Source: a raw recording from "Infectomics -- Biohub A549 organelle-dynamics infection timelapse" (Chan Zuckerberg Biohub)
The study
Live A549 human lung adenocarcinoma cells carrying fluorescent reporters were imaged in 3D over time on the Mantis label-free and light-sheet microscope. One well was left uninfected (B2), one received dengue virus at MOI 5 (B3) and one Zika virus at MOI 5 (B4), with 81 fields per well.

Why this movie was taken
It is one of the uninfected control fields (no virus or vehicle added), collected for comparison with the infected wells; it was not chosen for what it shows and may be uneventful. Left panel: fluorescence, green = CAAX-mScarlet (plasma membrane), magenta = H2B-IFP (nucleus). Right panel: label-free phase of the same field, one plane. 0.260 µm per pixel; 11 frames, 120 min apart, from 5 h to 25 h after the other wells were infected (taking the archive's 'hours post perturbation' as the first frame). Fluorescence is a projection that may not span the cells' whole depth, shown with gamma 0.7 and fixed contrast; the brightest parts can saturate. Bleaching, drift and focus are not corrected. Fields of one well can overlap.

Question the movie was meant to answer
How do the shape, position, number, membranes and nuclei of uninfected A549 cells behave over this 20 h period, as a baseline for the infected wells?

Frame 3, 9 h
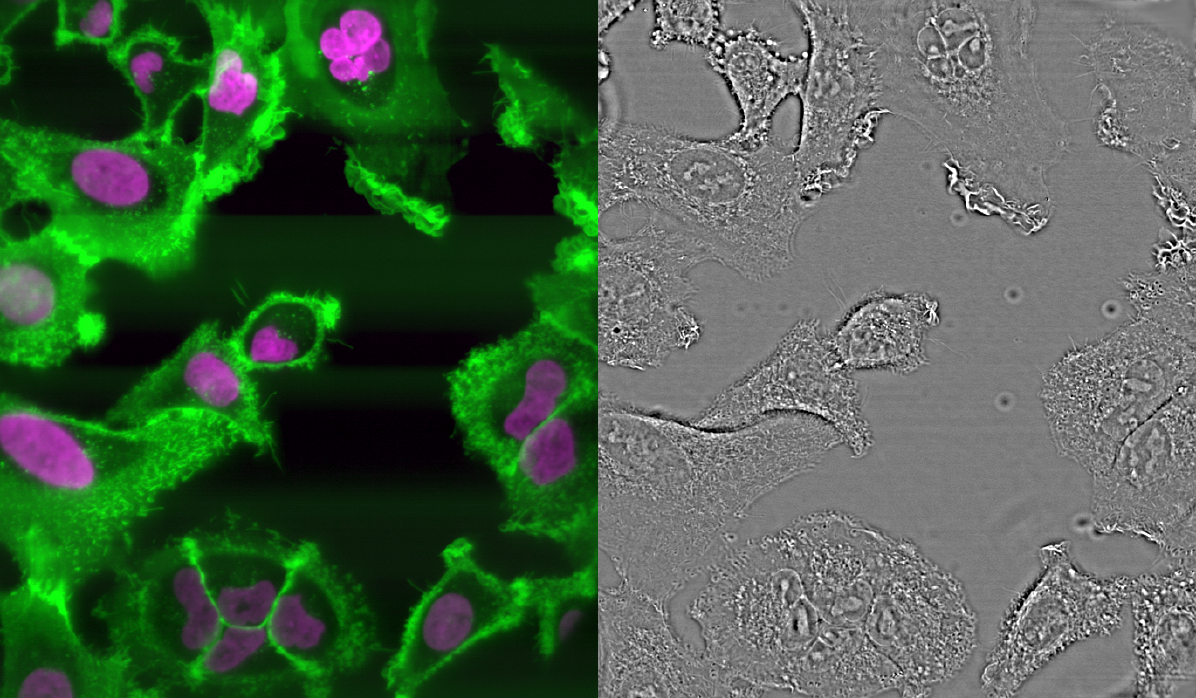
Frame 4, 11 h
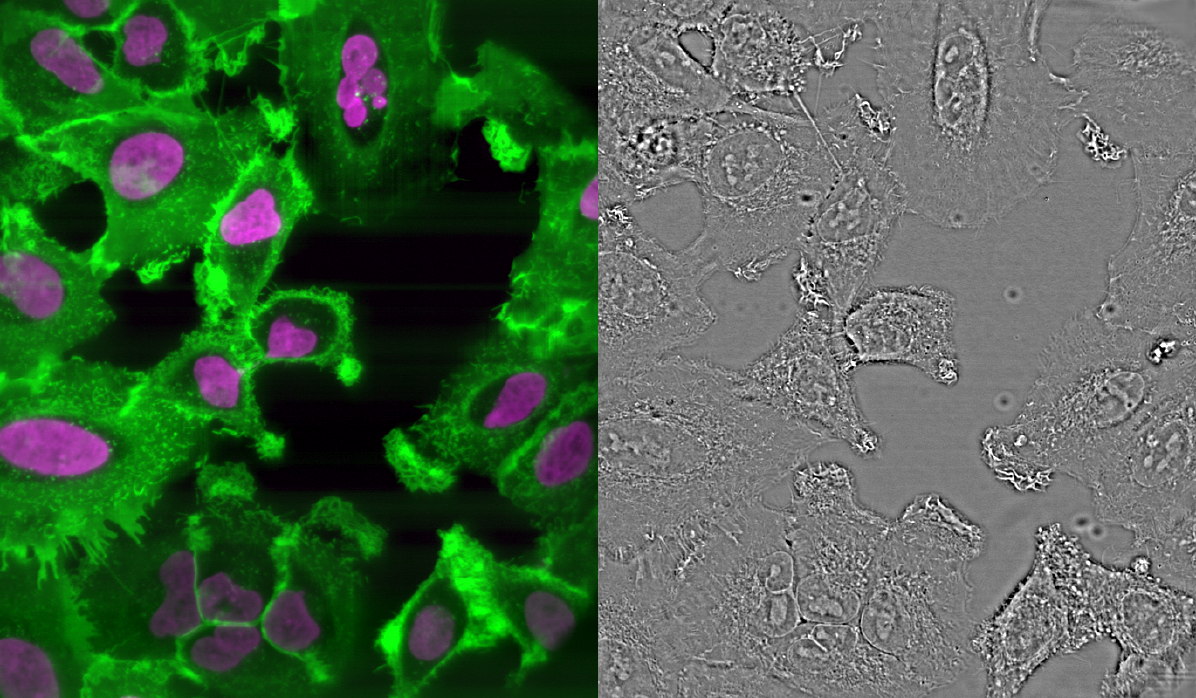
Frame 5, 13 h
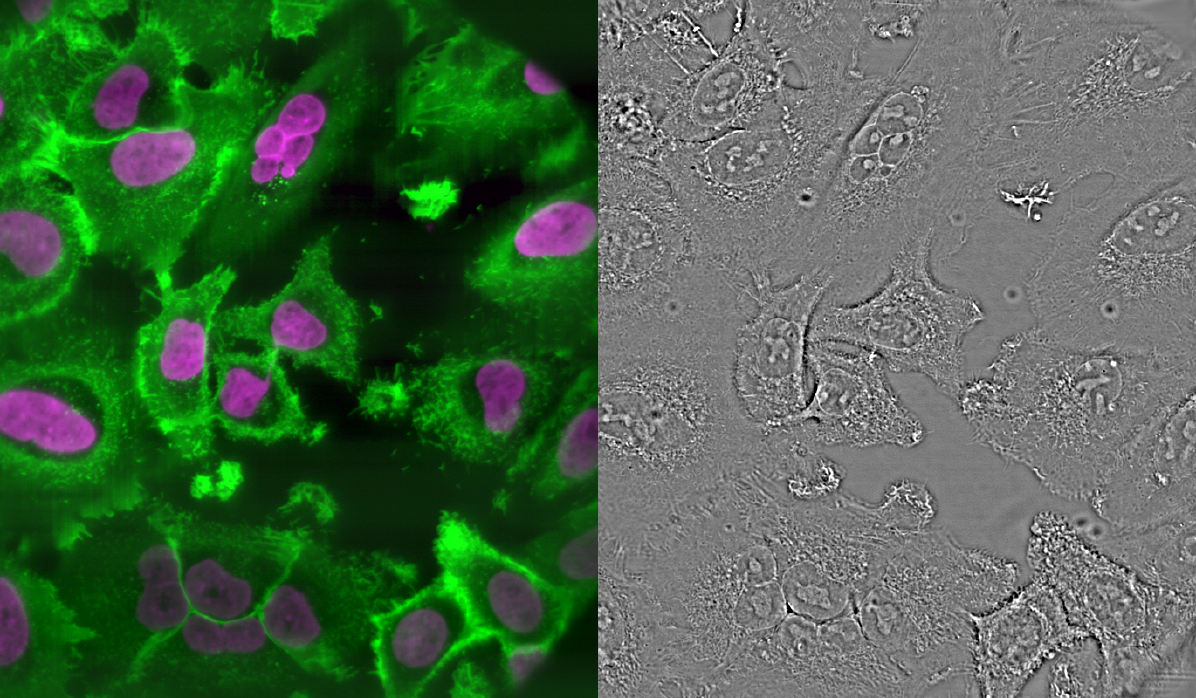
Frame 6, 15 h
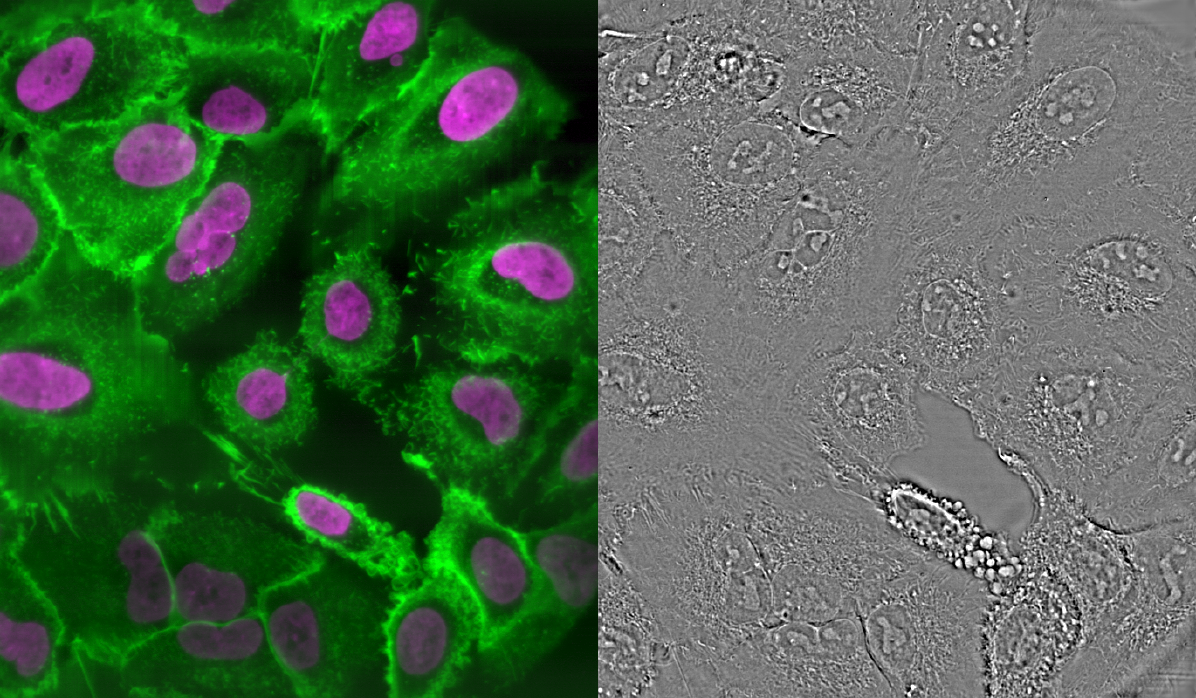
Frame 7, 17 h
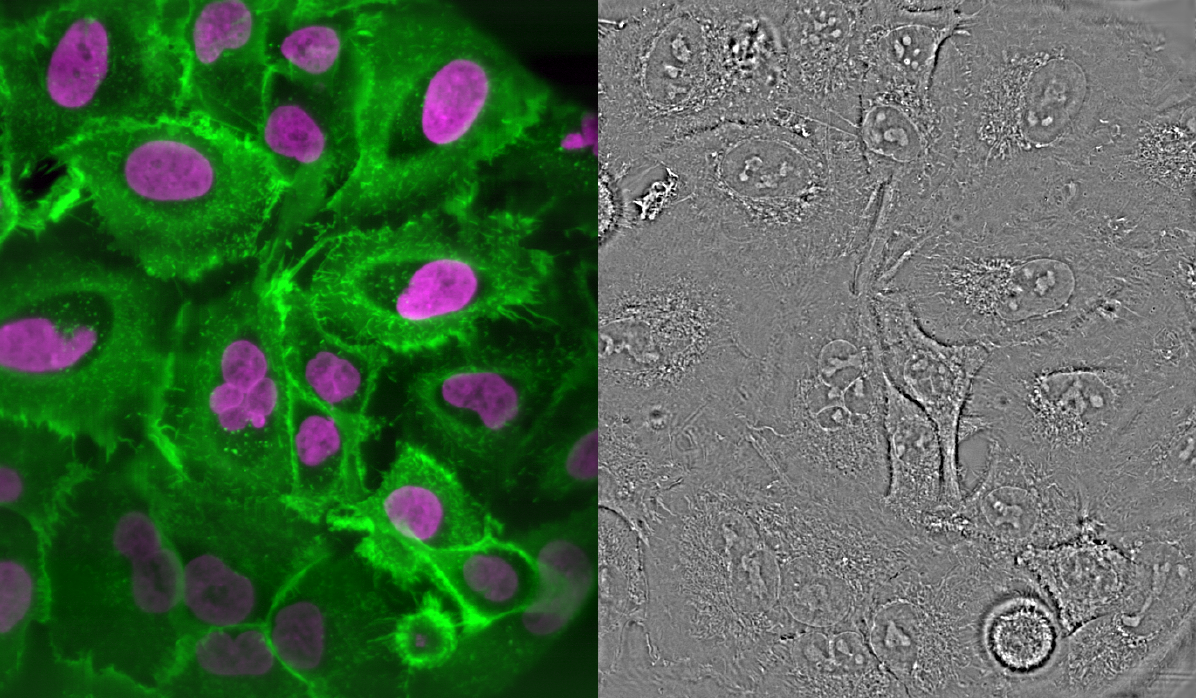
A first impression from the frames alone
A chromatin bridge lasts about 14 h of stretching and squeezing, and its cells may then become binucleate. The frames show an H2B strand linking the two nuclei at most time points from 9 to 23 h. It stretches at 13-15 h and the nuclei are squeezed together at 17 h. At 25 h the notes read two touching nuclei in one outline with no CAAX seam. Established: unresolved bridges can delay abscission and lead to furrow regression. Inference: regression happened here after the cells had separated in outline for hours, which would be unusually late. Weak point: the upper sister was already lobed at 21 h. The 25 h pair could therefore be one lobed nucleus, with the smaller nucleus to its side being the other sister. The bridge is firmer than the merger.

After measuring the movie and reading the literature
DNA-bridged sister cells merge again 14–18 hours later
In one pair of sister cells tied by a thin thread of DNA after dividing, the membrane between them was present for about 14 hours and then missing in the last frame, where both nuclei appear to share one cell.

What is missing comes first. The merger is seen in one frame, in one pair of sisters. The tests that would settle it (the full 3D stack, exchange of a cytosolic dye, a midbody marker) cannot be run on these files. One test went against it: if both nuclei are simply together, their summed H2B should hold, yet it falls 20% between 23 and 25 h, and the lower sister's by 36%, while two reference nuclei fall 2% and 12%. Overlap or limited projection depth could do this, but I cannot show that.

What is seen is still clear. A mother cell whole at 7 h is replaced at 9 h by sisters joined by a thin H2B strand. It is there to 23 h, plain in five of eight frames and partial in three; it is 16 µm long at 15 h and shows a small gap at 17 h. Its upper end may be free at 23 h. Between the nuclei lies a CAAX seam. I measured the lowest membrane signal that any route from one nucleus to the other must cross. It is 2.7-3.4 times the local level in all eight frames from 9 to 23 h, and 1.15 at 25 h. The same test finds a membrane in six of six frames of a pair with touching nuclei (2.7-5.2), and between this pair and its neighbour at 25 h (2.9-3.3). The phase border disappears too.

The nuclei at 25 h match the sisters in mean H2B, shape and, for the upper one, nucleoli. The right-hand nucleus is too dim to be the lower sister, though its total is higher than that of the neighbour I assign it to. I put the merger at about 80%.

A likely reading is a spontaneous bridge that kept the canal open until the furrow regressed. Cause and mechanism are untested, and fusion of fully separate sisters remains possible. The projection could hide a sheet of membrane lying flat; it is less likely to hide an upright one, which the control shows well. No averaging over time was involved.

Of five other movies, one dengue field has two bridged pairs. One loses its seam 6-10 h after division; the other's bridge breaks. Debris follows in both places. So two of three followed pairs merged, only one of them late, and nothing links this to infection.

No paper comes with the record. The nearest, PMC3343085, saw three bridged mammary cells become binucleate at 4.6-12.0 h, and strings at 21.3 h. What is left as new is one later case, in untreated A549, with the membrane in view.

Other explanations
1) f11 pair is one lobed upper nucleus and the right-hand nucleus is the lower sister. For: the right nucleus's integral (321) exceeds the neighbour it is assigned to (213-234), and U+L at f11 would be double the upper sister. Against: upper sister's integral would have to double (458 to 934) in 2 h; right mean 214 v 357 (neighbours 175-199); five neighbours at both f10 and f11. ~7%.
2) Separate cells overlapping, seam out of projection. For: lower sister's H2B falls 36%, as if partly hidden or out of depth. Against: barrier 1.15, v 2.72-5.15 in 6 of 6 touching-nuclei control frames; phase border lost; both rims in one plane. ~12%.
3) Fusion of fully separated sisters. Not tested; strand crossing the seam to 23 h argues for an open canal. ~25% given a merger.
4) Strand is bleed-through or nuclear edges: 6-16 µm in dark space, follows the pair as they turn. <3%.
5) Virus: not possible in this uninfected well.

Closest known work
Nearest: PMC3343085 (opened passages), human mammary cells with telomere dysfunction or bleomycin damage, H2B-GFP. In the long series 5 divided after breakage, 3 became binucleate, 4 stayed joined by a string; binucleation 4.6-12.0 h after anaphase; strings still seen at 21.3 h. Same: persistent string then merger, mixed fates. Left as new: one later case (14-18 h), in untreated A549, with a membrane marker showing the seam present then absent.
PMC12577367 (opened passages): HeLa; ~10% binucleation with spontaneous bridges, ~50% with ICRF-193. Regression timing not found in the passages read.
PMC8699595, PMC12217976, PMC12940321, PMC8160109 (opened passages): state that unresolved bridges can end in furrow regression or breakage, or that canal actin and MsrB2 prevent regression.
PMC4910772 (opened passages): nanotube-induced binucleation, different cause. Steigemann 2009 is cited there but was not opened.

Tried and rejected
Steady stretching: rejected, length peaks at 15 h and falls at 17 h. Breakage at 17 h: not favoured, strand continuous at 19 h. Conserved H2B as proof of merger: failed at three cut-offs. Touching pair in 000002/001002 as a second merger: rejected, a CAAX barrier remains in 6 of 6 frames; used as the control. One line measured in the bottom cluster of the main field, f1, dropped to 1.1 at one offset (9.1 at another), so single-line ratios are position-sensitive; the route test replaced them. Bridge frequency between wells: not attempted, too few fields.

